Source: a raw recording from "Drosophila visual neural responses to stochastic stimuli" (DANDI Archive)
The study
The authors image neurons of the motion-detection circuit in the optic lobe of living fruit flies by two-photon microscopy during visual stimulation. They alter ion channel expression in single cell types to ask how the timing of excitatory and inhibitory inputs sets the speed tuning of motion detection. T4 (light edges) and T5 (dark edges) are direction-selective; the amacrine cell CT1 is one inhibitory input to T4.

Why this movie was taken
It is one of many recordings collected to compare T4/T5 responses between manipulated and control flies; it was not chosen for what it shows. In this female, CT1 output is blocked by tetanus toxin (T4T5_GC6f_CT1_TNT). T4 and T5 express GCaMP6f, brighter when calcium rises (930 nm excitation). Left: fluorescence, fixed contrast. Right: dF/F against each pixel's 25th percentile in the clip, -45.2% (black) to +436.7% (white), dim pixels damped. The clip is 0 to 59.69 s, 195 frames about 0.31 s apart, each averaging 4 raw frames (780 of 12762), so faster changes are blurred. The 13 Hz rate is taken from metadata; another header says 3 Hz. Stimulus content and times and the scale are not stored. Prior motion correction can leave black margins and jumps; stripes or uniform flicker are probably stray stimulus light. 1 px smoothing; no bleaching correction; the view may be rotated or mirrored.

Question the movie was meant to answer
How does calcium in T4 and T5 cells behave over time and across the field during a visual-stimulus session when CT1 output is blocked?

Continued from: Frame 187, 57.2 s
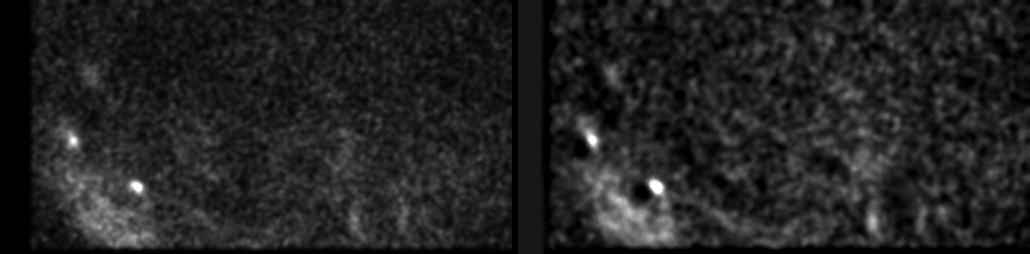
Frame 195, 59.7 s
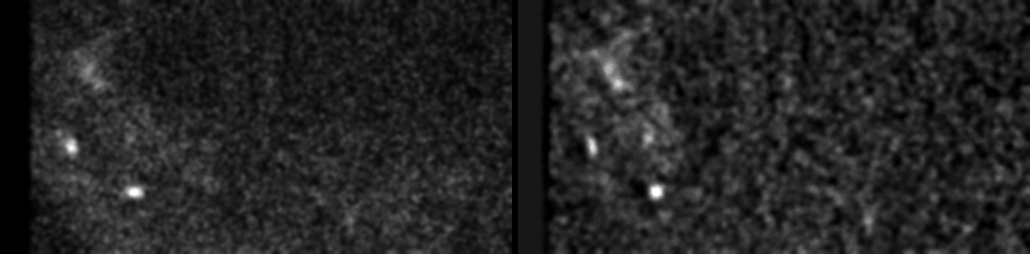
Activity in the edge band finishes filling upward before it decays, and as the clip ends a different group of T4/T5 processes becomes active. The band's lower part starts to fall by 57.5 s while the part near the upper punctum still rises, peaking at 57.8 s; both are well down by 58.8 s and only faintly raised at 59.4 s. That decline of over a second probably reflects waning entry rather than GCaMP6f alone, so slow recovery is less unique to the first bout than I implied.

By 59.7 s calcium rises by about 70% in a branched patch beyond the upper punctum, with a smaller spot inward. The puncta barely move in this step, so shift cannot explain it. This is the branched site where the first sweep began at 10.8 s, then too about two seconds after the band brightened and as stray light was rising, as it is now. A repeat of that stimulus about 49 s later would explain it, though the clip ends before any sweep can be seen.

The thin neurite near the lower margin comes and goes as the tissue shifts, so its earlier flicker is weaker evidence of activity. With CT1 blocked, responses stay patchy and transient.

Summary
T4 and T5 cells compare excitation with offset inhibition, each over a small patch of visual space, so a moving edge should raise calcium in neighbouring cells in turn. Here they stayed mostly near rest and responded in brief, local bouts. After a weak rise near the tissue edge (9.2–10.2 s), the first bout (10.8–13.2 s) swept through successive processes away from that edge; its last cluster recovered slowly, until about 19.7 s. A weaker second sweep (23.1–25.2 s) took largely the same route in the same direction. The third (33.2–36.0 s) first jumped between sites, then swept toward the edge through neighbouring processes, and a fainter one (45.8–48.0 s) repeated that direction. Between them, a slower response (41.5–44.6 s) stayed in the far processes. The band near the edge rose again (56.0–57.8 s), and the site that began the first sweep lit at 59.7 s. A faint field-wide light, probably stray stimulus light, rose around the first and third bouts and fell around the second and the 46–48 s bout. Two standing puncta stayed bright throughout, so their dF/F mostly reported tissue shift. Toxin in CT1 should remove its GABA release, yet most cells still returned to rest between bouts.

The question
The movie answers this partly. With CT1 output blocked, calcium in T4/T5 cells rises in sparse patches, passes to neighbouring processes within fractions of a second, and mostly returns to rest within a second or so. The frames from 10.8 to 13.2 s and 34.5 to 35.7 s show the two clearest sweeps, in opposite directions; 29.8 s shows the resting state. Three control flies respond around the same four times, with the same rise and fall of stray light, and sweeps in a control also reverse between the first and third bouts. A shared stimulus of alternating light and dark edges, two in each direction, would explain this, though its content is not stored. Sweeps that reverse and use different processes suggest that direction is still separated here. Size, duration, selectivity and speed tuning cannot be judged from one minute in a few flies with different imaging planes.

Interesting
1. One cluster kept raised calcium for about six seconds after the first bout and stayed weakly raised from 36 to 46 s, but was near rest in the dim phases and cleared within 0.6 s after the second bout. Slow clearance as a fixed property is therefore unlikely; sustained drive in bright phases would fit. I am fairly sure of the signal, unsure of its cause. Compare steady light and dark at this site in CT1-blocked and control flies.

2. Sweeps away from the edge and toward it ran through neighbouring but different processes. They may be layers with opposite preferred directions. Confidence is moderate, from two bouts each way. Map direction tuning with logged edges and a layer marker.

3. The 41.5–44.6 s response came without a step in stray light. Two other CT1-blocked flies also show local responses away from the four shared times, whereas three controls are then largely quiet. Loss of CT1 inhibition might release such activity. Confidence is low, from few flies and short clips. Count responses during constant light in more flies of each genotype.

